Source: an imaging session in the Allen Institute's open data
# Fast motion silences most interneurons in the upper layers of visual cortex, and a few cells do the opposite

Inhibition is usually expected to grow with the strength of a stimulus. In this patch of mouse primary visual cortex, most inhibitory neurons behaved the other way round. They were highly active during six minutes of blank grey screen midway through the session. Their activity fell as a drifting grating gained contrast, and it nearly vanished when the grating moved fast. Of 571 inhibitory cells, 83% were suppressed by gratings drifting at 4–8 cycles per second, and only 6% were excited.

The few excited cells lay mostly deep in layer 2/3. Five of them acted almost as one cell, and their tuning was close to a mirror image of the majority's. Near the surface, another small group went quiet when the mouse ran and returned over about a minute as it settled. Vision and movement therefore changed which interneurons were active, as well as how active they were.

## The circuit and the experiment

Cortical inhibition comes from several families of cells. Parvalbumin (PV) cells inhibit the cell bodies of excitatory neurons and tend to track their summed activity. Somatostatin (SST) cells inhibit dendrites, and also most other kinds of interneuron, but largely spare each other. VIP cells mainly inhibit SST cells. Neurogliaform cells, common in layer 1, provide slow inhibition near the surface. Because these families inhibit one another, exciting one of them can silence the rest.

In this mouse, a female of about four and a half months, the calcium indicator jGCaMP8s was targeted to all inhibitory families at once. Eight planes, each 400 µm across, were imaged about 11 times a second at depths from 40 to 300 µm, from layer 1 to around the bottom of layer 2/3. No molecular identities came with the recording, so every assignment to a family below is a guess.

The mouse had no task or reward and was free to run on a disc. Over 63 minutes it saw 1,092 coarse gratings (25 degrees per cycle) drifting in eight directions, each for two seconds with a one-second gap. Two blocks varied contrast from 5 to 80% at a drift rate of 1 Hz. Two others varied drift rate from 1 to 15 Hz at 80% contrast. The long grey period came halfway through. The logged stimulus times ran 20 seconds early and were realigned, and the identity of each grating was inferred from its code number and the cells' responses.

The mouse ran for only about 8% of the time, mostly in the first half. Visual results come from the 894 trials on which it was still, unless stated otherwise. Activity is given as ΔF/F, the fractional change in a cell's fluorescence.

## Fast gratings shut down four cells in five

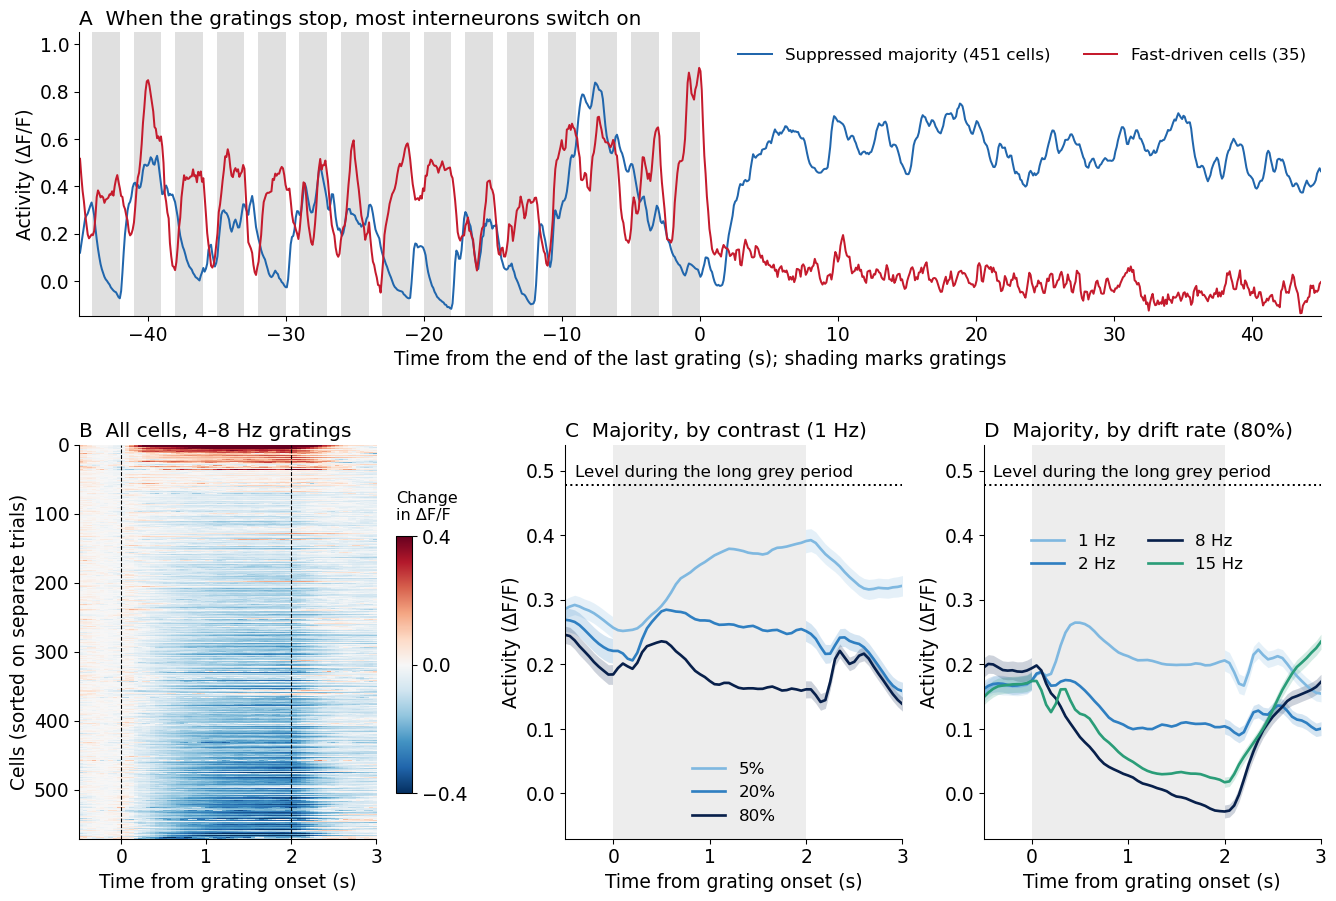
Gratings at 4–8 Hz pushed 474 of the 571 cells significantly below their level just before the stimulus, and raised 35 above it (panel B). Randomly shifted stimulus times typically produced no significant cells. Of the cells suppressed in the first drift-rate block, 99% fell again in the second, half an hour later.

Setting aside those that responded well to slow, strong gratings leaves 451 cells, called the majority here. They made up 70–88% of the cells at every depth. Their mean activity was 0.22 at 1 Hz, 0.11 at 2 Hz, 0.04 at 4 Hz and 0.02 at 8 Hz, with a slight recovery to 0.05 at 15 Hz (panel D). At 8 Hz their calcium events, a rough stand-in for spikes, fell to 9% of the level on the grey screen.

The surrounding mesh of inhibitory axons and dendrites, the neuropil, dimmed too, but it does not explain the result: 435 cells remained suppressed when its signal was subtracted in full. Nor did the suppression depend on the mouse being at rest. On 25 running trials with fast gratings, the majority started higher, at 0.25, and still dropped to 0.13. Strong 1 Hz gratings instead excited it during running, from 0.30 to 0.44.

Earlier work makes part of this familiar. High-contrast gratings at 1 Hz suppress many VIP cells while driving SST cells (Millman et al., 2020, eLife). In a survey using brief 2 Hz gratings, however, only the small Sncg family was uniformly suppressed. Responsive PV and SST cells were almost all excited, and the other families were mixed (Bugeon et al., 2022, Nature). Here the effect of a strong 1 Hz grating depended on context. It raised 41% of cells and lowered 9% in the drift-rate blocks, but raised 18% and lowered 30% in the contrast blocks, where cells started higher. It took faster motion to make suppression the rule. The affected cells are too numerous to be VIP cells alone, which suggests a mechanism that reaches several families.

## The majority favours grey or faint gratings, and recovers slowly

During the long grey period the majority averaged 0.48. Activity was 0.36 at 5% contrast and declined at every step to 0.18 at 80% (panel C), although calcium events were as high at 5% contrast as on grey. Cell by cell, 378 of the 571 were significantly less active at high than at low contrast, and 67 were more active.

The one-second gap between gratings was too short for recovery. Occasionally a grating was left out, which lengthened the gap. On ten such occasions in the drift-rate blocks, the majority stayed low for about 1.5 seconds and reached its grey-screen level after about four. A similar delayed climb followed the last grating before the long pause (panel A). Each grating thus arrived in a circuit still suppressed by the one before, perhaps through slow inhibition or adaptation of the cells' excitatory inputs.

This complicates the apparent response to faint gratings. The population rose by 0.09 during gratings of 5–10% contrast, but it rose about as much on nine trials with no grating. Some true excitation is likely, because the majority dropped by 0.07 when a 5% grating ended.

One observation goes against a simple preference for grey. While the mouse sat still in the brief grey that opened the session, the majority was nearly silent, at −0.04. Its later high activity may therefore depend on the animal's state or be an after-effect of stimulation. If so, it is a long one: the level only slipped from 0.53 to 0.44 across the six minutes.

## Two small populations are driven by strong gratings

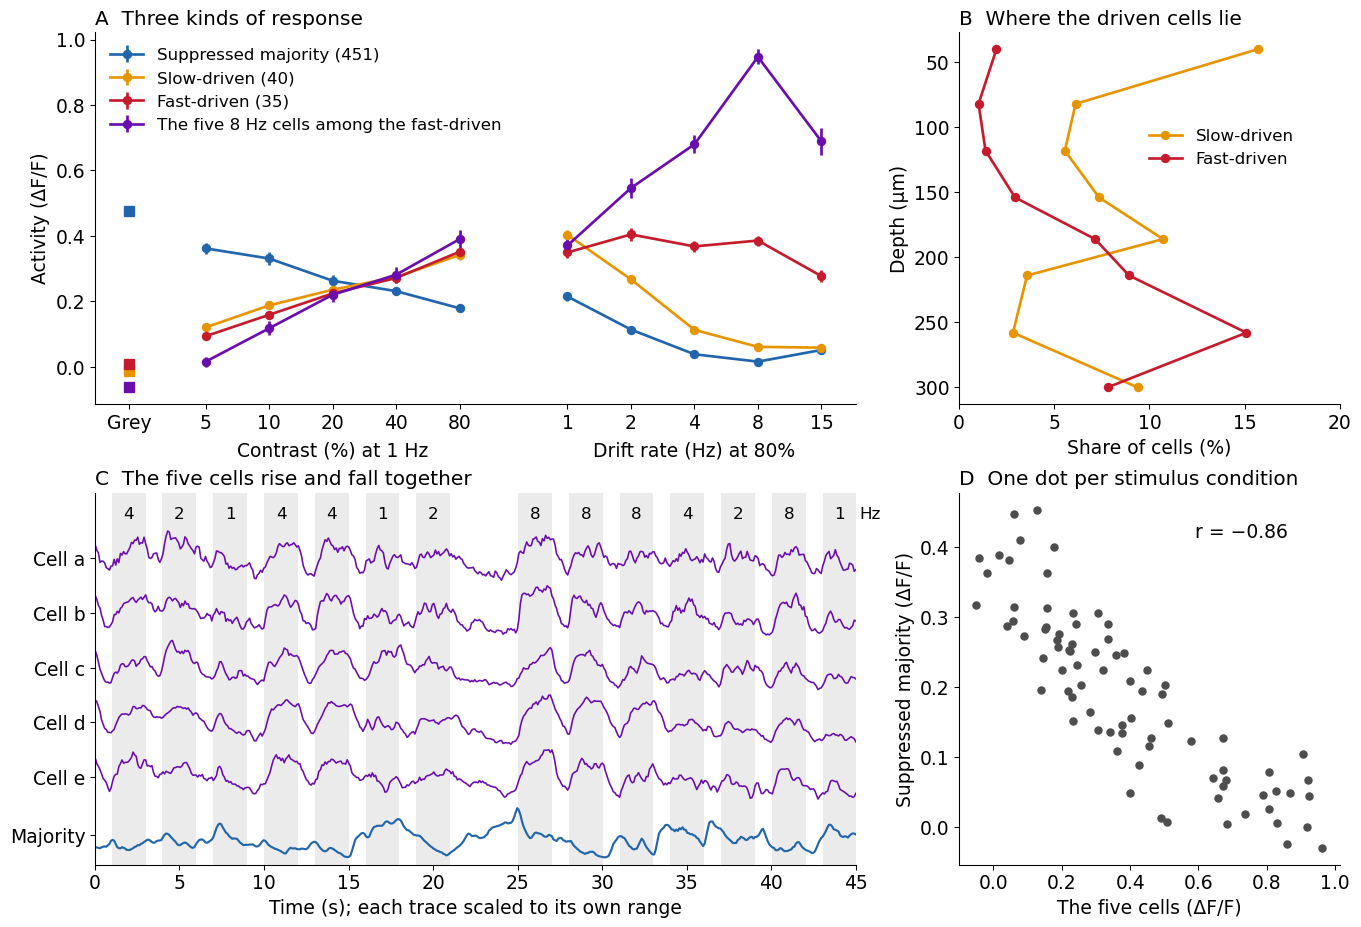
Two groups were quiet in the long grey period and grew more active with contrast. At 1 Hz their average contrast curves were almost identical, but drift rate separated them (panel A).

Forty slow-driven cells reached 0.40 at 1 Hz and only 0.06 at 8 Hz. All but two preferred the slowest rate, and 23 were significantly suppressed by fast gratings. They occurred at every depth, including 8 of the 51 cells in the layer 1 plane.

The 35 fast-driven cells held a mean of 0.35–0.40 from 1 to 8 Hz, although individual cells preferred different rates. They were concentrated at depth (panel B). They made up 1.4% of cells in the three planes down to 118 µm and 9% of cells below that, peaking at 15% at 258 µm. Another 45 cells fitted none of the groups, whose borders are partly a matter of convenience.

SST cells are known to prefer large, high-contrast gratings and are scarce in layer 1, so they are a good guess for many of the fast-driven cells. PV cells, also driven by gratings and absent from layer 1, are the main alternative. The slow-driven group, which extends into layer 1, is probably a mixture of types.

## Five cells mirror the rest

Sixteen cells significantly preferred 8 Hz to 1 Hz, and the same five did so most reliably in both drift-rate blocks. These five lay at 214 and 258 µm. Their mean activity climbed from −0.06 on grey to 0.39 for a strong 1 Hz grating and about 0.95 at 8 Hz, then eased at 15 Hz. At 8 Hz they responded almost equally to all eight directions.

They also fluctuated together (panel C). Across repeats of the same grating, the median correlation between two of them was 0.83, against 0.27 for pairs of cells in general. They were separate cell bodies, 47 to 315 µm apart. Their correlations remained at 0.63–0.86 after allowing for population-wide fluctuations. Their own fluorescence rose by 13–46% at 8 Hz while the neuropil around them dimmed by 7–8%. At least three other cells followed them nearly as closely, so the five are the core of a larger group. They probably pool the same broad excitatory input, and may also be electrically coupled.

Across the 80 stimulus conditions, on trials not used to pick them, their activity predicted the majority's with a correlation of −0.86 (panel D), mostly through contrast and drift rate. The mirror even includes the turn at 15 Hz, where the five weakened and the majority partly recovered. The five reached half their response in about 0.25 seconds and the majority reached half its fall in about 0.5 seconds, but the slow decay of calcium signals could explain that whole lead.

The tempting reading is that these are SST cells which silence the other interneurons. That fits the known wiring (reviewed in Dipoppa et al., 2018, Neuron), but single trials give it only mixed support. At 4–15 Hz, an unusually large response in the five did go with deeper suppression of the majority. The correlation was −0.42 in the first block but a non-significant −0.13 in the second. At low contrast the two rose and fell together, with a correlation of +0.58. Any inhibition between them must ride on a strong shared input.

An indirect route is also possible. Cells like the five could inhibit excitatory neurons and so remove the drive on which other interneurons depend. Mouse cortex is known to operate in a regime where interneuron firing depends strongly on such recurrent excitation (Sanzeni et al., 2020, eLife). Or fast gratings might reduce the incoming drive to most of this tissue. No excitatory cells were recorded, so these accounts cannot be separated.

## The majority shares one orientation bias

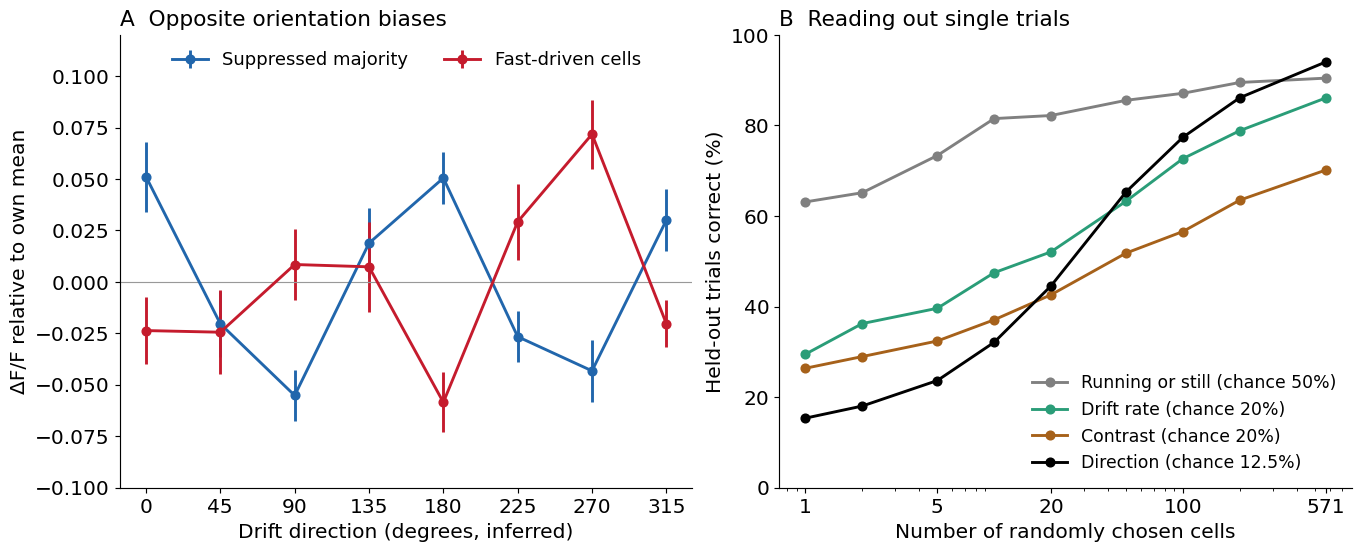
If preferred orientations were evenly spread among interneurons, they would cancel in the average. They did not (panel A). For slow gratings of 20–80% contrast, 413 of the 451 majority cells were more active for motion along one axis than along the perpendicular one, by 0.10 on average. The favoured axis is probably horizontal motion of vertical bars. The bias appeared in each of the four blocks, in 83–91% of these cells, and 395 cells kept it after full neuropil subtraction.

The fast-driven cells leaned the other way: 26 of the 35, including all five 8 Hz cells, favoured the perpendicular axis. The opposition between the groups thus holds for orientation as well as for contrast and drift rate. A common source of suppression with a mild orientation preference would stamp the reverse preference on all of its targets. A bias inherited from the visual input could do the same.

A few cells departed sharply from their neighbours. One at 214 µm was almost indifferent to contrast. It was silent on grey, yet reached 0.74 at 5% contrast and 0.82 at 80%, as if it signalled only that a slow pattern was present. One at 154 µm did not rise for strong gratings at 1–4 Hz, but rose by about 0.3 at 8 and 15 Hz in both blocks. Running raised this cell by 1.2.

## Direction lies in the differences between cells

Despite all their shared activity, the interneurons carried detailed information about the stimulus (panel B). For slow gratings of 20–80% contrast, a linear readout identified which of eight directions had been shown on 45% of unseen trials from 20 random cells. It reached 77% from 100 cells and 94% from all 571. The population's average activity gave only 15%, close to the chance level of 12.5%. Direction is therefore carried by differences between cells. Each may sample a somewhat different set of tuned excitatory neighbours, although untracked eye movements could contribute.

The whole population identified the five drift rates on 86% of trials and the five contrasts on 70%. The rare cells were the most informative. Twenty fast-driven cells gave 69% for direction, against 43% for twenty from the majority. The best 8 Hz cell alone told 8 Hz from 1 Hz on 93% of trials in the later block.

Coarse distinctions needed few cells, whether they concerned movement or vision. Ten random cells told running from stillness with 82% accuracy, 8 Hz from 1 Hz with 86%, and one axis of motion from the perpendicular one with 77%.

## Shallow cells that wait for the mouse to settle

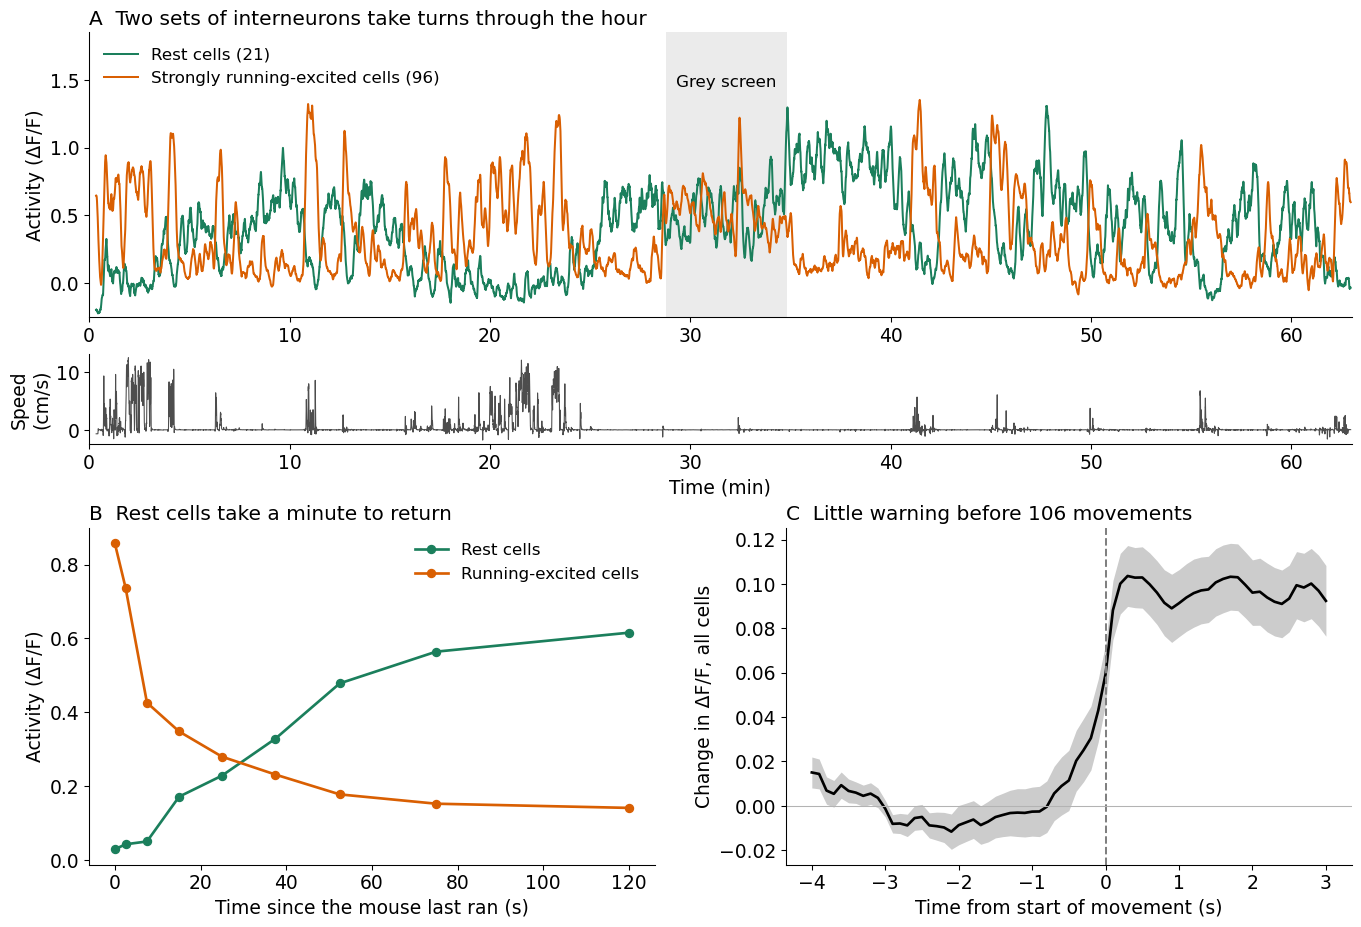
With the stimulus accounted for, running raised the activity of 61% of cells and lowered that of 10%. The balance changed with depth. Running excited 35% of cells in the layer 1 plane and 76% at 258 µm. It suppressed 17% of cells in the top three planes and 6% of those below.

Twenty-one cells, called rest cells here, dropped by more than 0.2 during running. Eighteen lay within 118 µm of the surface. Through the hour they alternated with the 96 cells that running excited most strongly (panel A). They kept doing so on still trials, with a correlation of −0.43 across repeats of the same grating. They seem to follow an internal state of which running is only the visible extreme.

They were slow to return (panel B). Once the mouse stopped, the running-excited cells lost half their activity within 5–10 seconds. The rest cells had barely begun to recover by then. They rose from 0.03 during running to 0.33 after 30–45 seconds and about 0.6 after one to two minutes. The rise was visible after 9 of the 11 bouts that were followed by a full minute without running.

Part of that slowness belonged to the mouse, which kept fidgeting after a run. At 20–45 seconds after running, the rest cells stood at 0.13 just after a twitch, but at 0.45 if the mouse had kept still for 20 seconds. A shift of the focal plane is an unlikely cause of their silence, since their calcium events fell to about a quarter during running.

Bugeon and colleagues found that one neurogliaform subtype, Lamp5-Lsp1, fires most during quiet, synchronised brain states. They linked such preferences to inhibitory acetylcholine receptors. The rest cells could be of that kind, released as acetylcholine or another arousal signal fades. Neither pupil size nor cortical rhythms were available to test this.

## Movement comes with little warning

The mouse began 106 movements, from twitches to runs, after at least three quiet seconds. Average activity began to creep up about half a second beforehand. It was over halfway to its peak as the disc started to turn, and completed a rise of about 0.1 within another 0.2 seconds (panel C).

Single movements were hard to foresee. On a scale where 0.5 is chance and 1 is perfect, the pattern across cells distinguished a coming movement from continued stillness with a score of 0.54 between one second and half a second beforehand, which was within chance. The score was 0.63 at 0.6 to 0.2 seconds beforehand, and 0.93 in the half second after the start. The early signal may reflect postural adjustments, since the disc was already stirring slightly. These interneurons appear to receive an arousal or motor signal at about the time the body moves, with no sign of lengthy preparation.

## What this adds up to

In this one field in one mouse, interneuron activity was redistributed in two ways. Within a second, strong and fast visual motion shifted it from hundreds of interneurons to a few dozen, mostly deep in layer 2/3. Over tens of seconds, settling down shifted it from running-excited cells to a small group near the surface.

A count of active cells does not measure the inhibition that excitatory neurons receive. A few strongly active cells may supply a great deal of it, and calcium imaging can under-represent fast-spiking PV cells. Molecular identification could test two guesses: that the five 8 Hz cells belong to a single type, SST or perhaps PV, and that the shallow rest cells are neurogliaform.

